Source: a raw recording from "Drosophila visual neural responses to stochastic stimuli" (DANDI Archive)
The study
The authors image neurons of the motion-detection circuit in the optic lobe of living fruit flies during visual stimulation, and alter ion channel expression in single cell types to ask how the timing of excitatory and inhibitory inputs relates to speed tuning.

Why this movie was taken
It is one of many recordings in the collection, not chosen for what it shows. By its label it is a genetic control: CT1 (an amacrine cell) driver with no manipulation, female fly. T4 (light edges) and T5 (dark edges) direction-selective neurons express GCaMP6f, brighter when calcium rises; two-photon, 930 nm. Left: fluorescence, fixed contrast. Right: dF/F against each pixel's 25th percentile in the clip, -29.9% (black) to +316.7% (white), dim pixels damped. The session included isolated bars; what was shown during this clip, and when, is not stored. The clip is the first 780 of 12762 raw frames, 4 averaged per frame (about 0.31 s), 0 to 59.69 s at the stated 13 Hz (the series header says 3 Hz, taken as an error). Smoothed by 1 px. Frames appear already motion-corrected, so black margins and jumps may occur; 6 raw frames were moved back. Horizontal stripes or uniform flicker are probably stray stimulus light. No bleaching correction. Scale unknown; the picture may be rotated or mirrored.

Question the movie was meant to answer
In a control fly, does calcium in T4 and T5 neurons change during the session, and if so where and when?

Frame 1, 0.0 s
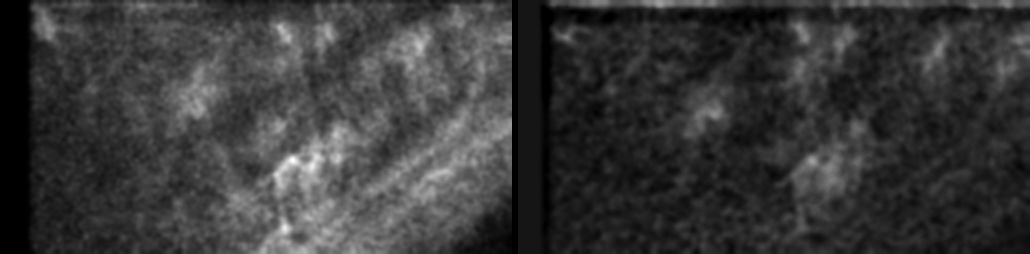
T4 and T5 are the first direction-selective neurons in the fly's motion pathway: T4 dendrites in the medulla read moving light edges, T5 dendrites in the lobula read dark ones. From other work, each type has four subtypes, tuned to four cardinal directions, whose axons end in separate lobula plate layers. Selectivity arises because neighbouring columns deliver excitation and inhibition with different timing; CT1, a GABAergic amacrine cell, contacts T4 and T5 dendrites column by column and supplies part of that inhibition. Here CT1 carries its driver but no manipulation, so the recording should show T4 and T5 responding with inhibition intact, a reference for flies with altered channels.

At the start, a few groups of neurites hold calcium modestly above their own low level, while most of the neuropil sits near it. The clearest is a branched cluster in the centre, with smaller patches scattered around it, probably arbors of a few neighbouring cells. The oblique fibrous band is bright in GCaMP6f fluorescence yet flat in dF/F, so its brightness reflects indicator content or resting calcium, not current activity. The field is probably lobula plate, but this frame cannot confirm that, separate T4 from T5, or tell evoked from spontaneous activity.

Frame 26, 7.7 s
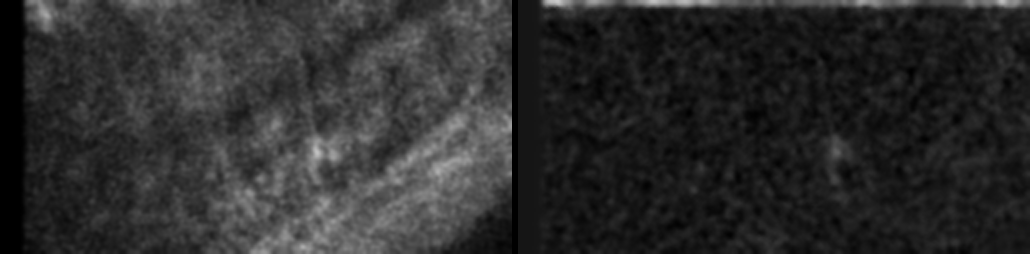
Most of the T4/T5 arbors active at the start have returned to low calcium, but one small part of the central cluster stayed up, and a second patch has responded late. The scattered patches and most of the branched cluster are gone by 1.2 s. GCaMP6f releases calcium at roughly 1 to 5 per second at 20 °C (PMC5138832), so this fits a brief shared response ending, with calcium pumped out of the terminals. The fibrous band stays bright, which argues against general dimming.

The remaining spot, part of the earlier cluster, holds about 40% above its own baseline for several seconds, reaches about 60% at 5.5 to 6.8 s and is fading at 7.7 s. That outlasts the indicator's decay, so its cell is probably receiving sustained or repeated input. A slight tissue shift bringing a bright process into focus could look the same, and the image does move. A patch in the upper centre, weakly up at 1.5 s and again from 4.9 s, peaks at 6.8 s and is gone by 7.4 s, probably a second local response. Without stimulus timing, none can be called evoked.

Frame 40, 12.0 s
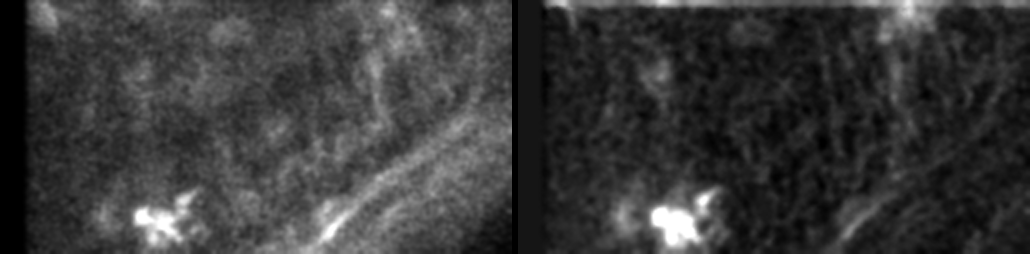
A very strong calcium response is starting in T4/T5 neurites far from the fibrous band and already stepping toward it. One compact group, at baseline at 11.4 s, reaches the top of the dF/F range, above 300%, at 11.7 s. By 12.0 s it has roughly halved, while a larger group beside it and nearer the band takes over at the same level. A rise this steep suggests strong depolarisation opening voltage-gated calcium channels, with excitation briefly outweighing inhibition. Elsewhere, a terminal just above the far end of the band is up at 11.1 to 11.4 s, and a patch at the upper edge is up from 11.4 s with a thin neurite running from it. Several cells are therefore active within about a second, as a shared visual input would produce, but stimulus timing is unknown.

Before this the neuropil was mostly quiet. The central spot faded by about 9 s, and a few sites in the row beside the band and at the upper edge rose only weakly. Band strands brighten from 8.3 s, are mostly lost by 10.5 s and return by 11.7 s; they could be axons carrying calcium or fibres shifting through focus. The surrounding neuropil keeps its fine structure throughout, so movement is an unlikely cause of the new bright groups.

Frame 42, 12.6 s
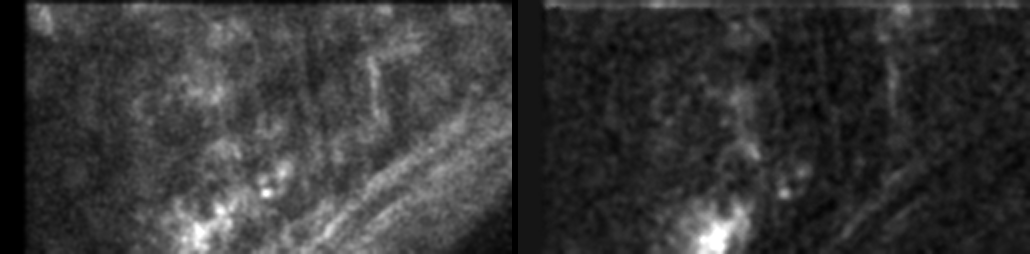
Calcium activity is passing from one set of T4/T5 arbors to the next, along the length of the fibrous band and toward it. The group that led at 11.7 s is down to about 35% by 12.3 s. The lobes brightest at 12.0 s still average about 190% at 12.3 s and fall to about 80% by 12.6 s, while neurites nearer the band take over, followed by separate small spots further along. A weaker patch nearer the upper edge is replaced in the same direction, also by fresh patches. The thin neurite and the band hardly move sideways, so the tissue did not simply slide.

Because T4/T5 axons keep the retinotopic order of their columns (PMC6797552), such a sequence is what an edge or bar crossing the visual field would produce, each cell responding as it enters its receptive field. Each site loses about half or more of its signal every 0.3 s, a pace GCaMP6f can follow, so no focal shift is needed to explain the handover. Four other flies from bar-stimulus sessions in this dataset also become active at about 11 to 13 s. That favours a visual cause, although the stimulus record is missing.

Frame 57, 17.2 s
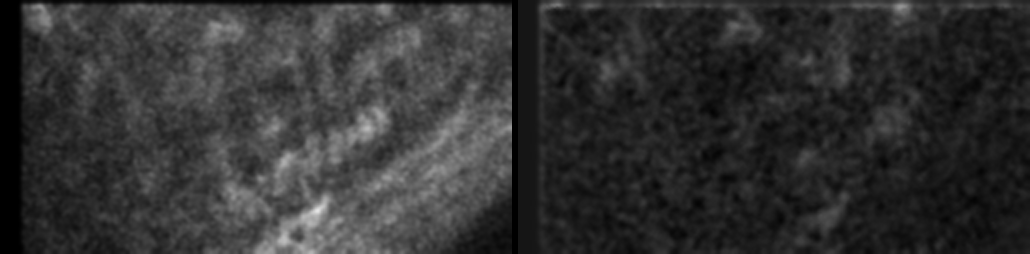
The travelling response finishes its path and the T4/T5 neurites then go quiet. At 12.9 s small lobes beside the band and neurites nearer the upper edge take over, at 13.2 s weaker sites still further along are up, and by 13.5 s little remains. Calcium therefore kept moving in one direction for about 1.5 s, then cleared at a pace GCaMP6f can follow. This supports my 12.6 s reading of cells excited in turn, and the neuropil keeps its fine structure through the sequence, so drifting focus is a poor explanation.

During the quiet stretch, only a curved process beside the fibrous band (13.8 to 15.7 s) and a patch near the upper edge stand out weakly. The patch rises at 14.5 s and is still about 50% up at 17.2 s, longer than the indicator's decay, so its cell probably receives weak sustained or repeated input. A branch beside the band appears at 16.9 s, and by 17.2 s several separate sites rise modestly together, including neurites in the row along the band and a branch at its margin. This may be the start of another shared response, far weaker than the last, but slight tissue movement could also produce it.

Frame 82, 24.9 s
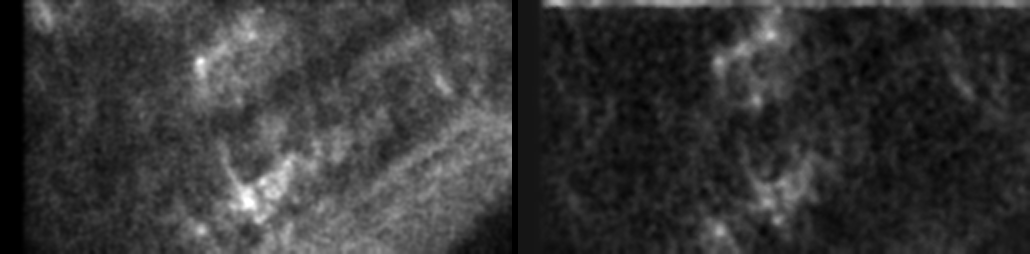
A second travelling response is crossing the T4/T5 neurites along much the same path as the one at about 12 s. A compact group far from the band, near where the first response began, lights up at 24.0 s. Its neighbours follow at 24.3 s and neurites nearer the band at 24.6 s. By 24.9 s the active sites are a branched cluster beside the fibrous band and, in parallel, a curved chain of swellings near the upper edge. The repeat comes 12.3 s after the first and is weaker, peaking near 220% rather than above 300%. The same sites recruited in the same order are what a bar crossing the visual field again in the same direction would produce. Other flies in this dataset also become active at about 24 to 26 s, so a shared stimulus is likely, although its timing is not stored.

The swellings look like presynaptic varicosities, where calcium entry would drive transmitter release. The modest rise at 17.2 s did not build into the shared response I suggested: its sites had mostly faded by 18.5 s, one small process further from the band stayed weakly up until about 20.3 s, and the neuropil was near baseline from 20.9 to 23.4 s.

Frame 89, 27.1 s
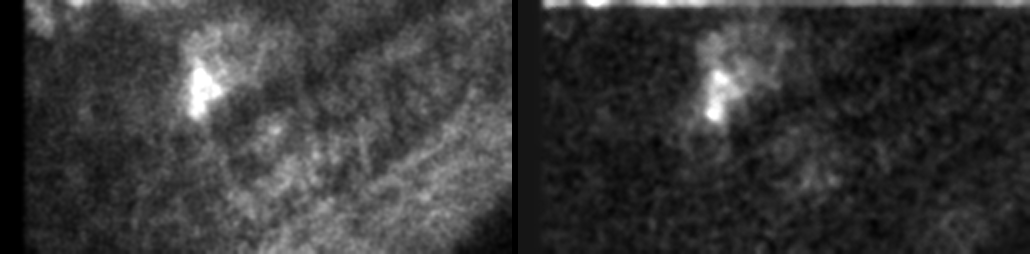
One T4/T5 arbor near the upper edge takes up a large amount of calcium, after the travelling response has died away. At 25.2 s both of that response's active zones have moved one step further along, and they then fade over about half a second, as expected of calcium clearance and GCaMP6f decay. By 26.8 s only weak patches remain. At 27.1 s a compact set of lobes reaches the top of the dF/F range, with fainter branches around it. It lies beside the end of the earlier chain of swellings, so a neighbouring cell or the same arbor may have been driven again, probably by strong excitation opening voltage-gated calcium channels. Sites along the fibrous band rise only slightly, so the strong response is local and does not repeat the travelling pattern. The other flies show no consistent peak at this moment, so it may be spontaneous or depend on where this arbor looks.

A curved neurite near the far end of the band is visible from 24.3 s, strongest at 25.8 s and gone by 26.8 s, with fibres entering the band beside it. Its gradual course could be calcium in an axon or a slow focal shift. Stimulus timing is unknown, so the new response cannot be called evoked.

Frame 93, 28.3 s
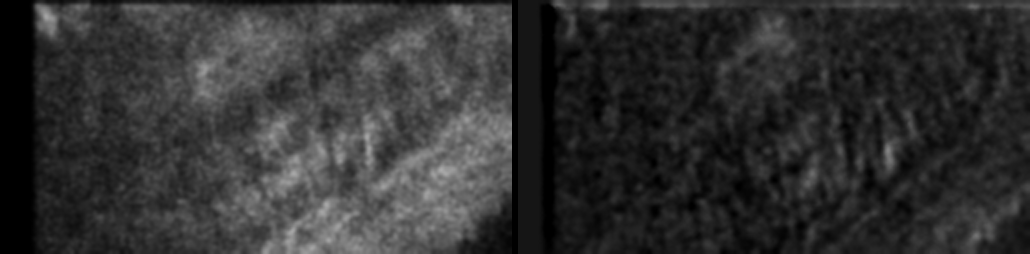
The strongly active T4/T5 arbor near the upper edge is recovering. It averages about 180% at 27.4 s, 80% at 27.7 s and 33% at 28.0 s, leaving only a faint patch. It fades in place and largely keeps its shape, as expected when excitation stops, calcium channels close and pumps clear the terminal. The pace, somewhat more than half lost every 0.3 s, is one GCaMP6f can follow, so this is better explained by a real calcium transient than by a focal artefact.

As it fades, a small curved group of neurites nearer the fibrous band rises weakly at 27.4 to 27.7 s, then subsides. This handover runs toward the band, as at 12.6 s, so neighbouring cells may again have been driven in turn, but it is much weaker. The thin, evenly spaced processes that stand out by 28.0 to 28.3 s are less convincing as calcium. They appear while the tissue is displaced sideways, so a bright process then sits where a dimmer baseline was measured.

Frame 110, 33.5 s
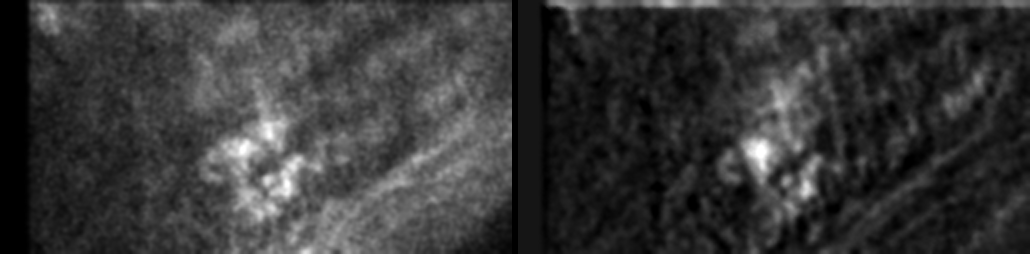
A third travelling response is under way, and it runs the opposite way. It began at 32.6 s with a patch and a short process at the far end of the row, where the earlier responses had ended. By 33.2 s neurites midway along, nearer the upper edge, are strongly up, and at 33.5 s a large T4/T5 arbor in the middle of the neuropil takes over, bright in both fluorescence and dF/F. Its brightest lobe is near the top of the range, and fainter neurites run toward the upper edge. Clustered lobes suggest axon terminals, probably depolarised by excitation that briefly outweighs inhibition. The order fits a bar or edge moving in the reverse direction and reaching columns in turn, but stimulus timing is unknown.

The preceding four seconds were mostly quiet. Only two patches, in the upper centre and at the upper edge, were weakly up from about 29.5 to 32 s, longer than indicator decay, so weak sustained input is possible there. The fine lines and band strands at 33.5 s coincide with the largest sideways displacement so far, which explains them better than calcium does. The displacement is far too small to create the arbor.

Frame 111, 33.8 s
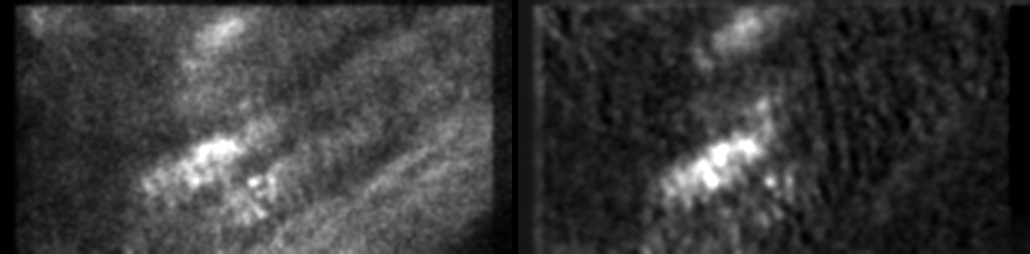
Calcium activity in T4/T5 is spreading from a compact cluster to a longer row of neurites. The lobe that was brightest at 33.5 s is probably now one end of the row. Swellings beyond it, including the dim curved one beside it, reach the top of the dF/F range, while lobes nearer the fibrous band weaken to a few small spots. A separate patch near the upper edge also brightens, so the response involves many cells.

The row runs roughly parallel to the band, as varicosities within one lobula plate layer might; the upper patch could belong to another layer, but that is a guess. Its advance continues the direction seen since 32.6 s, as neighbouring columns driven in turn by a moving edge would. Other flies in this dataset are active at about the same time, which favours a visual stimulus, although its timing is not stored.

The registered image jumps sideways, but by only about a tenth of the row's length, and the tissue's fine structure survives the jump. Movement can therefore account for the band losing its dF/F strands, but not for the row, which is bright in raw fluorescence too.

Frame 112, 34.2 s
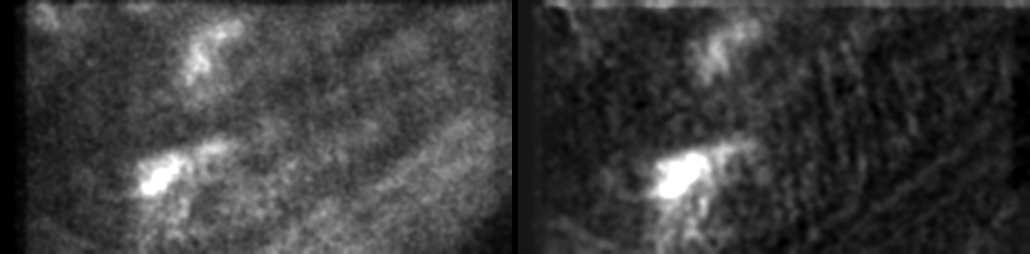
The calcium response is moving along the row of T4/T5 neurites, away from the fibrous band, and concentrating at the row's far end. Swellings there, only moderately raised at 33.8 s, now saturate the dF/F range and are very bright in raw fluorescence. The middle of the row has dropped to about a third of its peak, and the small spots beside the band are gone. The activity has therefore gone from cluster to row to far end in about 0.6 s, and from the opposite end of the neuropil in about 1.6 s, as expected if neighbouring columns were excited in turn by a moving edge.

The sequences at 12 and 24 s ran the other way, so the motion direction is probably reversed. The brightest neurites now also lie roughly one and a half to two times as far from the band as those active at the same positions along it before. Adjacent lobula plate layers are tuned to opposite directions, front-to-back beside back-to-front (PMC5582866), so a different subtype in the neighbouring layer is a reasonable, unproven explanation. The upper patch also extends away from the upper edge, in parallel, as one stimulus driving two groups would produce.

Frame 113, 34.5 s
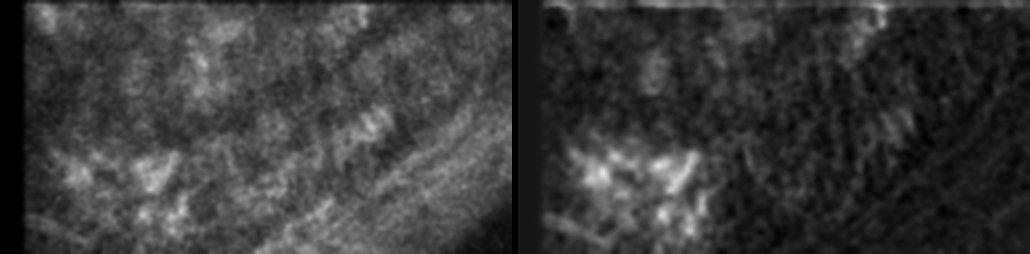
The calcium response passes beyond the far end of the row, reaching T4/T5 neurites still farther from the fibrous band that were near baseline at 34.2 s. The swellings that saturated the dF/F range then have dropped to a moderate level and now resolve into a streak and separate spots, while a new cluster of similar strength lights up beside them. This extends the outward sequence by another step, as expected if the next columns along were excited in turn by a moving edge.

The upper patch mostly fades as well, while a different site near the upper edge and, more weakly, short processes beside the band rise. These lie away from the main path, so a single travelling response does not account for everything.

A thin neurite below the new cluster barely moves, arguing against a large sideways slide. The fading swellings lose at least a third of their signal in 0.3 s, which GCaMP6f decay can produce, and their streaks become distinct as the overlying brightness falls. A focal shift is possible but not needed.

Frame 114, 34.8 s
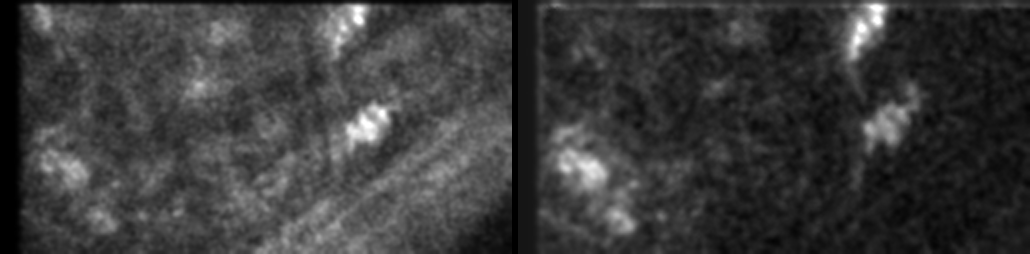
Two T4/T5 arbors well away from the outward sequence now take up calcium strongly, so the weak rises noted at 34.5 s were the start of a second response. The one near the upper edge approaches the top of the dF/F range, while the one beside the fibrous band becomes very bright in raw fluorescence but only moderately so in dF/F, since its baseline is higher. A faint thin neurite between them could be an axon connecting them or simply passing by. Because both sites rise over three successive frames, real calcium entry is more convincing here than a sudden focal change.

At the far end, the active region again shifts outward: the inner streak and spots fall to about a third of their level, while a compact group beyond them stays high. That still fits columns excited in turn and a signal clearing at GCaMP6f's pace behind the front. Two distant active zones, however, need a wider or second stimulus, or spontaneous activity.

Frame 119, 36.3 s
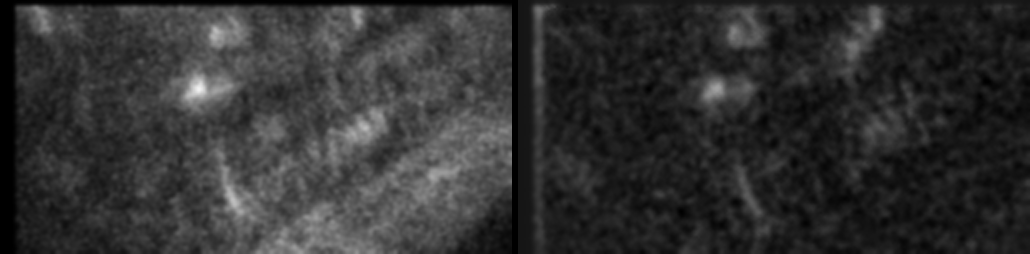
Two T4/T5 arbors, one at the upper edge and one beside the fibrous band, hold high calcium for about a second, unlike the earlier sequence that moved from site to site. Both stay bright in place through 35.7 s, lose a quarter to a third by 36.0 s and about half of the rest by 36.3 s, leaving faint remnants. Holding their shape for several frames supports real activity, probably maintained or repeated excitation outlasting inhibition, and the fall over about 0.6 s is what calcium clearance and GCaMP6f decay would give. The outward group at the far end is down to about a third by 35.1 s, with only a faint glow beyond it, so that sequence leaves the imaged neuropil there.

Meanwhile, a central spot rises gradually from 35.1 s and stays up, joined by a patch above it that is clearest from 36.0 s. Other cells are therefore probably becoming active as the first pair declines, perhaps under a shared drive, but stimulus timing is unknown. Fine parallel lines from 35.4 to 36.0 s come with a sideways displacement and vanish when it ends, so they say little about calcium. A curved neurite near the band appears as the pair fades.

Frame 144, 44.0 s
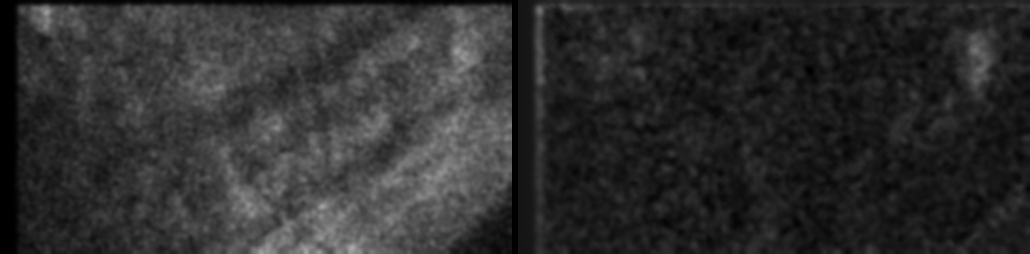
Several T4/T5 cells become active with overlapping timing, and their axons now show alongside their terminals. A curved neurite below the central spot strengthens from 36.3 s, holds from 36.6 to 37.5 s and runs up toward the spot. A second neurite leaves the fibrous band, bends and ends in a swollen patch; faint from 36.6 s, it and its patch are strongest at 38.5 to 39.4 s. The lobes beside the band respond again, peaking at 38.2 to 38.5 s and halving by 38.8 s. An axon and its terminal rising together is what depolarisation spreading into presynaptic sites would produce, so the band is probably an axon tract.

The central spot stays up from about 35 to 40 s, suggesting sustained or repeated excitation. Tract strands also sharpen and blur over this period, so refocusing may contribute.

By 41.5 s the neuropil is near baseline. A terminal near the upper edge, above the band, lights up at 42.5 s, nearly fades at 43.1 s and is up again from 43.7 to 44.0 s, which suggests repeated local drive. It sits where a terminal was active at 11.1 to 11.4 s. A patch farther off is weakly up at about 42.8 s. Stimulus timing remains unknown.

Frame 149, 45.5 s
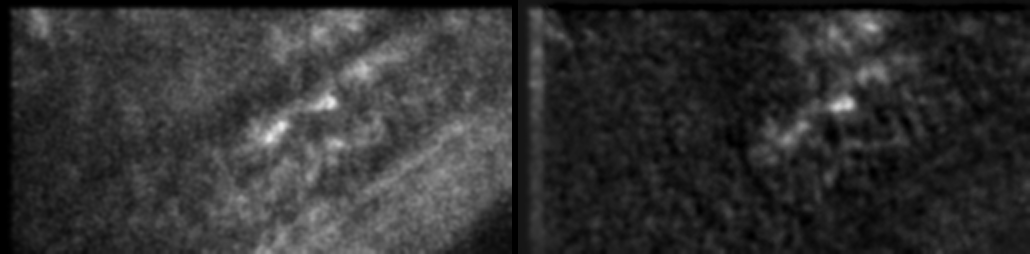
Calcium activity in T4/T5 is passing between groups of neurites and recruiting a long row of terminals, so the patch I called a local response at 44.0 s may be the first of a series. That patch holds through 44.3 s, then fades by 44.9 s. Two short processes nearer the band rise at 44.3 s, peak at 44.6 s and are mostly gone by 45.2 s, a pace compatible with GCaMP6f. A swelling farther from the band then brightens. By 45.5 s it is still up, and more swellings have joined it in a chain parallel to the band, with patches toward the upper edge.

The chain probably consists of varicosities of several neighbouring cells in one lobula plate layer. Its growth from one end fits columns excited in turn by a moving edge, but stimulus timing is unknown. Fine stripes in dF/F and a sharper band edge indicate tissue shift, which may have helped expose the chain; the earlier gradual rise and fall of the short processes is better evidence of calcium entry.

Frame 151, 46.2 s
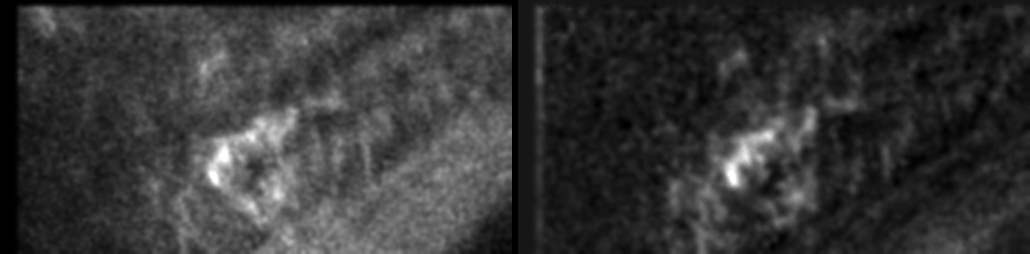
The response is advancing along the chain of T4/T5 terminals and recruiting a much larger arbor beyond its end, which supports the 45.5 s reading of a series. By 45.8 s a loop of branched neurites, mostly near baseline at 45.5 s, is strongly active from the chain to the band's margin. By 46.2 s its near-band side has weakened while its outer end has brightened, and fainter neurites farther along are rising. Behind this front, the chain's brightest swelling holds through 45.8 s and then fades, and the upper-edge patches subside, as expected if excitation ends there and calcium is cleared.

The path and direction repeat those of the sequence that began at 32.6 s: the pattern at 45.8 s closely resembles that at 33.5 s, 12.3 s earlier. Neighbouring columns excited in turn by a bar crossing again in the same direction would fit, and other flies in this dataset are active at about 45 to 47 s, but the stimulus record is missing. The loop probably comprises terminals of several cells; its dark centre could hold an unlabelled target dendrite, though that is a guess. The loop stays in place for two frames, supporting real calcium entry, while the fine parallel processes beside it come with a small tissue shift.

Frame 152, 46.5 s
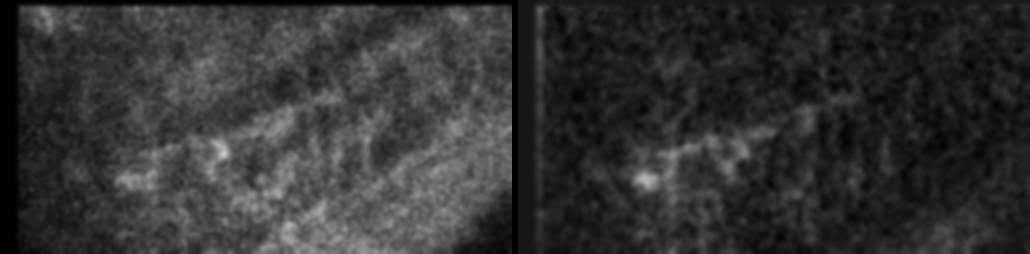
The T4/T5 response moves one more step outward and weakens. The loop's outer lobe, at the top of the dF/F range at 46.2 s, falls to about a third, and the rest of the loop to a modest level. A compact terminal beyond it, at baseline before, becomes the brightest site at about 170%, well below the loop's peak. This continues the direction seen since 45.5 s, as expected if the next columns were excited in turn by a moving edge, and again resembles the sequence 12.3 s earlier, though weaker. Stimulus timing is unknown. The fainter neurites I saw rising farther along at 46.2 s do not build; they stay weak while the new site lights up beside them.

A thin, beaded line of neurites now joins the old chain to the new site, possibly terminals aligned within one lobula plate layer. The fall of the loop is within the pace of GCaMP6f decay, and the line may show now because the brighter arbor around it has dimmed. A small tissue shift could also have helped expose it.

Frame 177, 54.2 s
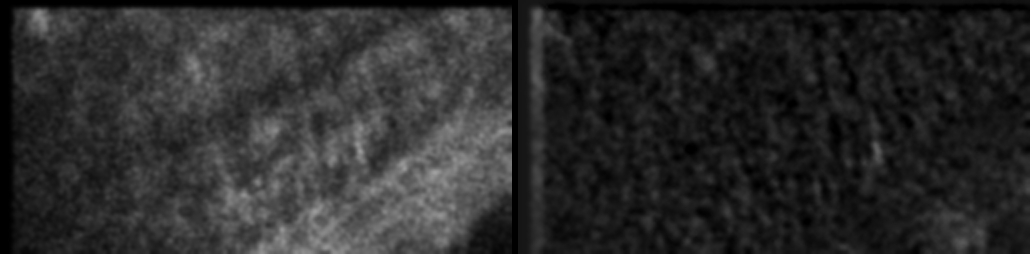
The T4/T5 sequence runs its last steps, and the neuropil then stays mostly quiet for about seven seconds. At 46.8 s the active terminal lies farther out, with a second spot beyond it, and at 47.1 s faint patches at the outer margin of the imaged neuropil are the last sites up. By 47.4 s nothing remains. The outward sequence therefore continued until it left the field or ran out of responding columns, with calcium clearing behind it.

What remains is weak and local. A curved neurite at the band's margin appears by 48.6 s, is strongest near 49.2 s, can be followed from the band around its bend at 50.5 s, and has nearly faded by 51.7 s. Its course supports the band being an axon tract, but no bright terminal accompanies it, so it may be an axon shifting into focus rather than becoming active. A jump in the tissue blurs the image at 52.0 s. A small hooked arbor near the upper edge is then modestly raised until 52.9 s and nearly gone by 54.2 s, probably a brief local response. The fine parallel processes follow the sideways shifts, so they say little about calcium. Most other flies in this dataset are also quiet from about 51 to 57 s, which fits a gap between stimuli.

